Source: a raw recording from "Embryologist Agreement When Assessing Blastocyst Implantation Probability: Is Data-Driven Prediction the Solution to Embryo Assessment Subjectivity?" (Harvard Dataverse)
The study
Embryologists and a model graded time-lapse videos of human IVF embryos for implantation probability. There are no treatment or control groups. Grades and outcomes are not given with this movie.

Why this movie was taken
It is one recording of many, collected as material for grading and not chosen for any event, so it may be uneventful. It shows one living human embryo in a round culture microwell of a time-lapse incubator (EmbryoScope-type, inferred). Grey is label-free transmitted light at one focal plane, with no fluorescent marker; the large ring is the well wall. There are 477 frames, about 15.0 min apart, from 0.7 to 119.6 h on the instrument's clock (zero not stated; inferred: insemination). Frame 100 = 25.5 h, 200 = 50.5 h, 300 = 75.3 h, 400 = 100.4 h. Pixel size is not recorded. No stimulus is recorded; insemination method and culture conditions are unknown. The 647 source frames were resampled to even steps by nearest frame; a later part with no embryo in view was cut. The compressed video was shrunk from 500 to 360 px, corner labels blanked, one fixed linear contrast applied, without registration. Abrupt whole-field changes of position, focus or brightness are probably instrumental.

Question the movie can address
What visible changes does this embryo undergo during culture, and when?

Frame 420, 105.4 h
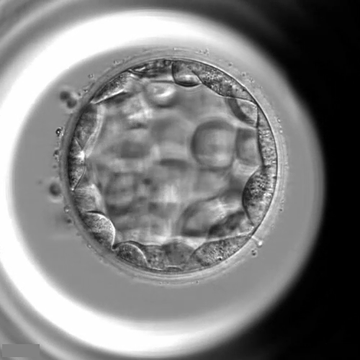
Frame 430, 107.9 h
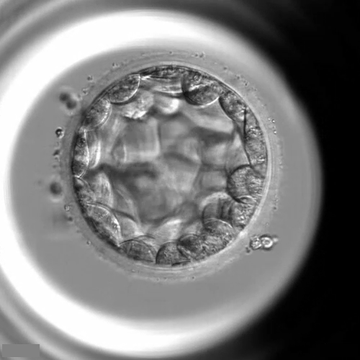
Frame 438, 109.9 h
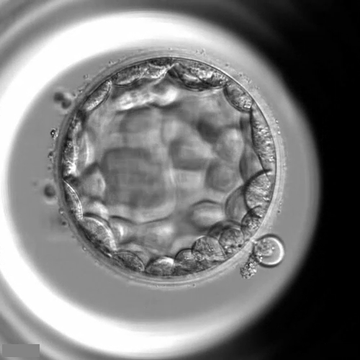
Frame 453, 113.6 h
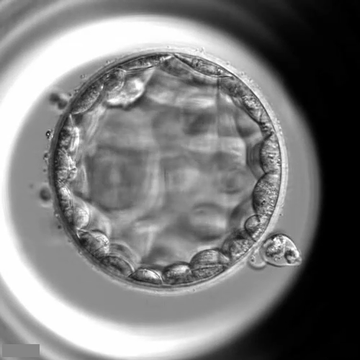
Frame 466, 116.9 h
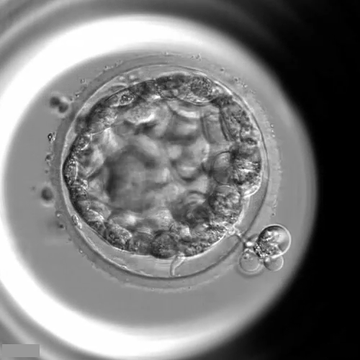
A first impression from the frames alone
One fixed narrow zona channel repeatedly extrudes trophectoderm material that breaks down, without hatching. Seen: a fine strand crosses the zona at 105.1-105.4 h. It swells outside into a smooth bulb by 105.9 h and vesiculates by 107.1-107.9 h. A second bulb forms at the same spot by 109.6-109.9 h and more blebs by 113.6 h. At 116.9 h a taut thread links the shrunken embryo to the outside cluster. The channel stays narrow to 119.6 h although the blastocyst keeps stretching the coat. The first bulb breaks down as the embryo deflates, but the second becomes vesicular from 110.6 h with no collapse, so loss of pressure alone cannot explain the breakdown. Known: trophectoderm processes and early herniation through the zona occur in mammalian blastocysts. Inference: a strand appearing before the bulb could mean active protrusion into the channel followed by pressure-driven blebbing. Serial amputation of cell material through a pore too narrow for a nucleus is an unusual failure mode of hatching.

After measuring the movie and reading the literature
Expanding embryo squeezes blebs through a zona hole
As this human blastocyst swells, cell material comes out repeatedly at one tiny fixed spot in its shell and breaks down outside, probably through a small hole left by sperm injection, and two of three other embryos show a similar extrusion.

The deciding tests - insemination record, other focal planes, nuclear or viability dyes, pressure change - were not available, so cause and mechanism are inferred; what follows first is seen.

From 105 h a thin thread crosses the zona at the lower right and inflates outside. The first reader's sequence is confirmed: strand at frame 419, bead at 420, smooth bulb from 421, vesicles at 426-427, shrivelled by 429-430. A second bulb comes out at 437 beside the remnant, is vesicular by 440-441, and more blebs follow. At 466-467 a tether joins the shrunken embryo to the outside cluster, so this is not loose debris. Frame resampling or compression could not make this, but limits order to 15 min and width to about 2 px.

Both measured bulbs (2 of 2) leave at 40-41 degrees about the embryo centre, through a strand 1.6-2.3 px wide. Later readings (4.3, 7.9 px) are contaminated by blebs, so a narrow pore to 119.6 h is unmeasured.

Swelling is the likely driver. Radius is 108 px when the first bead emerges, falls to 100 px as that bulb shrivels, and is back at 108 px for the second. Against a strict size rule, later blebs appear at 115-119 px and at a fitted 102 px, some without growth. The second bulb vesiculates while radius rises, so the reader is right that pressure loss is not needed. Active protrusion rests on one frame and an automatic test found no strand before 419; it is not excluded.

Similar extrusions occur in 2 of 3 other movies, one clearly vesiculating while the embryo stays expanded, the other out of focus; the one little-expanded embryo shows none.

The hole is probably the ICSI track: 4 of 4 eggs lack cumulus at about 1 h, and the channel is about 100 degrees from the first polar body. No open track is seen early; a faint patch nearby does not match exactly.

Nearest paper opened, PMC8933899, reports trophectoderm herniation in human time-lapse, cites a slit in ICSI blastocysts (Inoue 2019, not opened) and suggests the pipette hole matters mechanically. In mouse, 10-um openings trap blastocysts, while a ~1-um breach let no cytoplasm out under hypotonic shock, which counts somewhat against a very narrow pore. What remains is the frame-by-frame course in one embryo.

'Failure of hatching' cannot be judged, as the embryo leaves the view after 119.6 h. 'Amputation' and 'too narrow for a nucleus' are untested. The record does not mention this; the source paper was not found.

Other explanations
1. Active trophectoderm projection enters the channel first, then blebs (first reader). For: strand one frame before the bead; strand visible at 436 before bulb 2; blebs forming on the size plateau. Against: the embryo is expanding at both first onsets, and a passively filled channel looks the same. Test (membrane/actin imaging, shorter intervals, z-planes) not available. ~20% as main driver; mixed action not excluded.
2. Ordinary start of hatching by zona lysis. For: day-5 timing; herniation of a few cells can be the first sign of hatching. Against: fixed site, no widening measured 105-110 h. Later width unknown and the embryo leaves the view. ~12%.
3. Sperm-penetration slit after conventional IVF. Mouse cytoplasm can leave by such a breach under hypotonic shock. Against: eggs free of cumulus at ~1 h. ~10%.
4. Laser or biopsy opening. No sudden hole or handling jump at onset (frame differences 5-8 at 416-424); an earlier, undocumented opening cannot be excluded. ~5%.
5. Unattached debris or image artefact. Rejected: continuous strand, frame-by-frame growth, tether at 466-467. <2%.
6. Expulsion of a dying cell rather than a bleb of a healthy one. Vesiculation without deflation fits either; nuclei cannot be seen. ~20%, overlapping with the main account.

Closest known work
Nearest opened: PMC8933899. EmbryoScope human blastocysts; herniation of one or a few TE cells as first sign of hatching, with expansion continuing; discusses the ICSI pipette hole as a possible mechanical cause of smaller ICSI blastocysts. Left as new here: only the frame-by-frame course (strand, bulb, breakdown, second bulb at the same spot).
Inoue et al. 2019, J Assist Reprod Genet, 'Failure of complete hatching of ICSI-derived human blastocyst by cell herniation via small slit and insufficient expansion despite ongoing cell proliferation': no PMC id found, NOT opened; known from its title and the summary in PMC8933899. Probably the closest of all; frozen-thawed; it may already describe this course.
PMC3606362 (opened): mouse; 10-um zona openings give early hatching but more trapped blastocysts. Same failure mode, larger holes, other species.
PMC5911372 (opened): mouse; cytoplasm leaves through a zona breach under hypotonic shock; a ~1-um drilled breach gave no leak. Different stage and stimulus, and the ~1-um result counts somewhat against extrusion through a very narrow pore.
PMC11532623 (opened): review of 8-shaped hatching through small slits; concerns ICM splitting.

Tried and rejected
No tool calls remain, so no test was added at the final check. Texture segmentation leaked into the well wall and was discarded; a circle fit was used. It was checked by overlay at 412, 424, 430 and 466; at 466 it follows the zona rather than the shrunken embryo, it is poor at 398, and fits at 467-471 are unchecked. Its area column includes zona texture (non-zero before any bulb) and was not used. An automatic search for the strand before frame 419 found nothing above zona texture. The early bright zona patch was tested as the needle track by polar unwrapping; a few degrees off, so not claimed. Circle fits in the other movies jump, so onset size is not compared there. Polar body to bleb angles in the other movies were not used: YRTF is moved between frames 200 and 300 and CDYK's blebs are out of focus. Strict size-gating was rejected because later blebs appear at other radii.
Raw-data handling: resampling 647 to 477 frames drops frames and limits order and onset to about 15 min, but cannot create a bulb growing over many frames or a tether. One focal plane cannot give the pore's true width or depth, and compression plus shrinking to 360 px blurs anything near 2 px. There is no averaging or z-projection.

